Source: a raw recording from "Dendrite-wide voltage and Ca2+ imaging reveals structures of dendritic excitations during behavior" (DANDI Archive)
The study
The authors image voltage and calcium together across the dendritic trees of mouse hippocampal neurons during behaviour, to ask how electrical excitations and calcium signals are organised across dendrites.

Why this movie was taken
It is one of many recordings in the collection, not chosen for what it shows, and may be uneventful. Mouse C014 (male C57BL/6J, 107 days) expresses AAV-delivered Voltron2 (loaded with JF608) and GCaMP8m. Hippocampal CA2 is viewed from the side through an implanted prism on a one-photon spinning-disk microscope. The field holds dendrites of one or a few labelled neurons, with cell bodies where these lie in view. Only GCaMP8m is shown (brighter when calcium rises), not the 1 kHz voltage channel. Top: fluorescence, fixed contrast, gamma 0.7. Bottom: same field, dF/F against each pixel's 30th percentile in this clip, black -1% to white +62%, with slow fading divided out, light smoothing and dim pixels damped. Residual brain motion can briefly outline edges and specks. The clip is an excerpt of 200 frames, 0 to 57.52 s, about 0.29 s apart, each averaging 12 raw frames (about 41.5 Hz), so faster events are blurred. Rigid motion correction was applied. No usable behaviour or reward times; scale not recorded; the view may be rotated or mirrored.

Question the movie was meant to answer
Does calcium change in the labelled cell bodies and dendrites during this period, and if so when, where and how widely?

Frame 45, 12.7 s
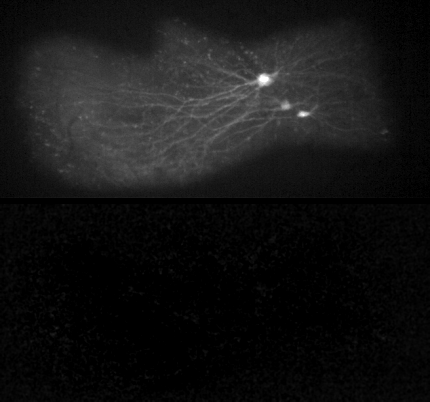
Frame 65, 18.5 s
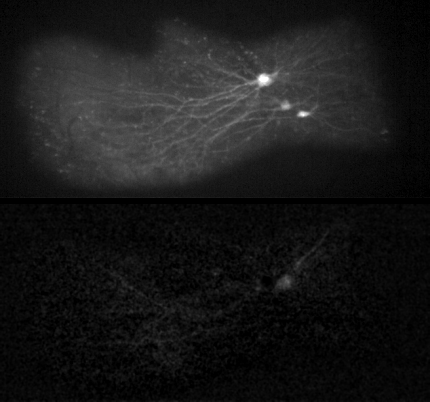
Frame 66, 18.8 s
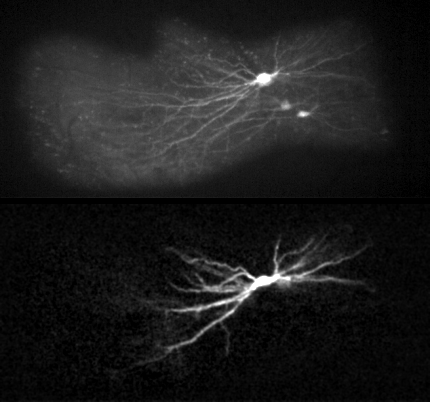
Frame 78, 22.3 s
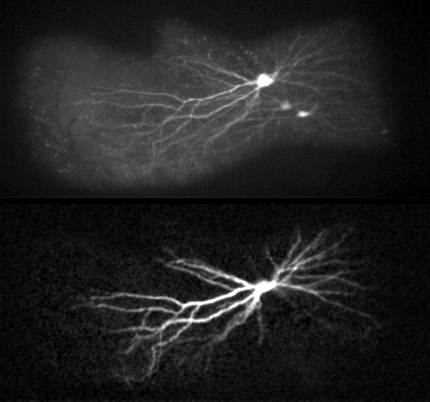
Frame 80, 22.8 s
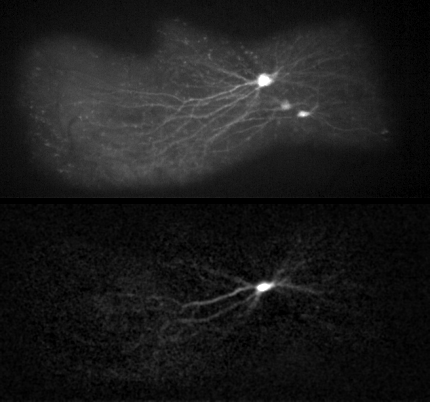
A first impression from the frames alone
Limbs of one fork-shaped dendritic tree light together at some times and alone at others. Seen: around 9.5-9.8 s all limbs of the fork carry calcium together. At 8.1 and 41.0 s a curved stretch follows the lower-limb course with the upper limb dark or nearly so. At 36.1 and 49.1 s, and as a beaded stretch at 43.4-43.6 s, a segment follows the upper-limb course with little in the lower limb. The notes treated several of these as unrelated segments of unknown parentage. Established: calcium from a backpropagating spike usually enters many branches of a tree, while local dendritic spikes or clustered input can be confined to one branch. Inference: if this is one tree, switching between whole-fork and single-limb events suggests compartmentalised dendritic excitation, which a dim spiking soma alone explains poorly. Crossing dendrites of different cells remain the main alternative.

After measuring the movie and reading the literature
Fork-like dendrites: one prong is separately active
In a mouse's hippocampus, thin branches that look like one forked dendrite brighten together at some moments and in smaller groups at others; one prong is clearly active on its own and is probably a different crossing dendrite, and whether the rest is one tree lit branch by branch cannot be told from this film.

The tests that would decide this claim (tracing the dendrites to their cell bodies in a z-stack, and the paired voltage signal) cannot be run from this film, so whether the fork is one neuron is untested.

What is seen: thin dendrites in the distal apical field of a CA2 recording form a fork that brightens as a whole near 9.5 s. I traced each limb and measured it against its flanks in every frame. Outside large somatic events there were 15 onset frames, against 0-5 on shifted control paths and no negative ones, so the activity is real.

The first reader's grouping is wrong in one respect. The 'lower limb' is two limbs: the inner one lights at 8.1 s (with some middle limb), the outer one at 41 s. The outer limb was dark in 10 of 15 onsets, including one in which the inner limb reached 11.7%, and its solo average shows a smooth dendrite with its own trunk. It is probably another cell's dendrite crossing the fork, though it joined the others in 5 of 15 onsets, and another cell is inferred, not traced.

For the upper, middle and inner lower limbs the case is weak. A fixed-scale test made the missing limbs look impossible by noise. A fairer test, with free scale and larger noise, rejected one common pattern in only 2 of 13 non-template onsets after correction (frames 8 and 99), or 6 of 13 uncorrected at p<0.005. The two events the first reader relied on most, at 8.1 and 36.1 s, do not survive that correction. The 36.1 s event also includes the lower limb's tip, and frame 126 is its decay.

Projection could produce this appearance: one-photon light sums dendrites from several cells and depths, and nearly coincident dendrites look like branches. Averaging 12 raw frames could merge successive activations into a 'joint' event. The clip is 2,400 of 24,271 raw frames, so the counts are small. Against overlap, solo and joint courses agree within a pixel, with the same width, and the junction follows both limbs. For overlap, the upper limb's far end differs between events, and no visible soma owns the fork.

No other movie repeats it firmly (0 of 5; one weak resemblance in C017). The source preprint was not found. Nearest known work opened is PMC13475495, on partly independent distal dendrites in CA3; only the CA2 setting would be new, and PMC10153397 states the parentage problem met here.

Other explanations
1. U, M and LI are one tree with branch-confined excitation (LO crossing or not): about 20%. For: shared junction and courses; single-pattern rejection in 2 of 13 (strict) or 6 of 13 (p<0.005), more than chance. Against: 11 of 13 fit one pattern under the strict cut; the f29 and f125 events do not survive; no z-stack, soma or voltage.
2. U, M and LI are one tree active essentially as a whole at different strengths, with apparent single-limb events from noise and overlap: overlaps with the best explanation and is allowed by most events. It does not explain f8 and f99, or LO.
3. All four limbs one tree: about 8%. Against: LO dark at f25, separate trunk. For: LO joins 5 of 15 onsets.
4. Backpropagating spikes failing in some branches: a variant of 1; not separable without voltage.
5. Motion or display artefact: below 2% (0-5 control onsets v 15; 0 negative).
6. Axons: unlikely from the branching, not tested.

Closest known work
Nearest opened: PMC13475495 (keyword passages), CA3 pyramidal cells in behaving mice: distal apical dendrites are more independent of the soma, distally initiated spikes are relatively compartmentalised, single-short-branch events are rare. Same: in vivo hippocampal distal apical calcium. Differs: CA3, known parentage. What would be left as new is only the region (CA2), and that is not shown here.
PMC10153397 (opened, keyword passages): CA3 dendrites; says many distal dendrites connect to somata out of the focal plane and correlations alone cannot link them. This is the limit met here.
PMC4270080 (opened, keyword passages): CA2 dendritic Na+ spikes in slice and model; CA2 trunks split within 50-100 um into several secondary branches. Differs: not in vivo, no calcium map.
PMC9640570 (abstract only): branch-specific dendritic spikes in awake PV+ interneurons.
PMC8979587 (abstract only): branch-selective backpropagation calcium in layer 2/3.

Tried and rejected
Tests the claim needs but that cannot be run: tracing in a z-stack, the 1 kHz voltage signal, raw 41.5 Hz timing. Ownership by a visible soma: not supported. Fixed-scale template test: kept, but too favourable because its scale was set by the one brightest limb; the free-scale test is the fairer one and weakened the claim. Frame 126 as a clean upper-limb event: withdrawn, it is the decay of 125. Frame-wise combination counts: not used as event counts because many are decay tails. Automatic search for local events: too many false positives (negative control 19 v 43 in main, 39 v 92 in C017), used only to choose frames. Frames 117-118, with M and LI lit just after another cell's event, were not taken as parentage. The motion estimate in a check was truncated and is not used; a check failed and was rerun as a check.

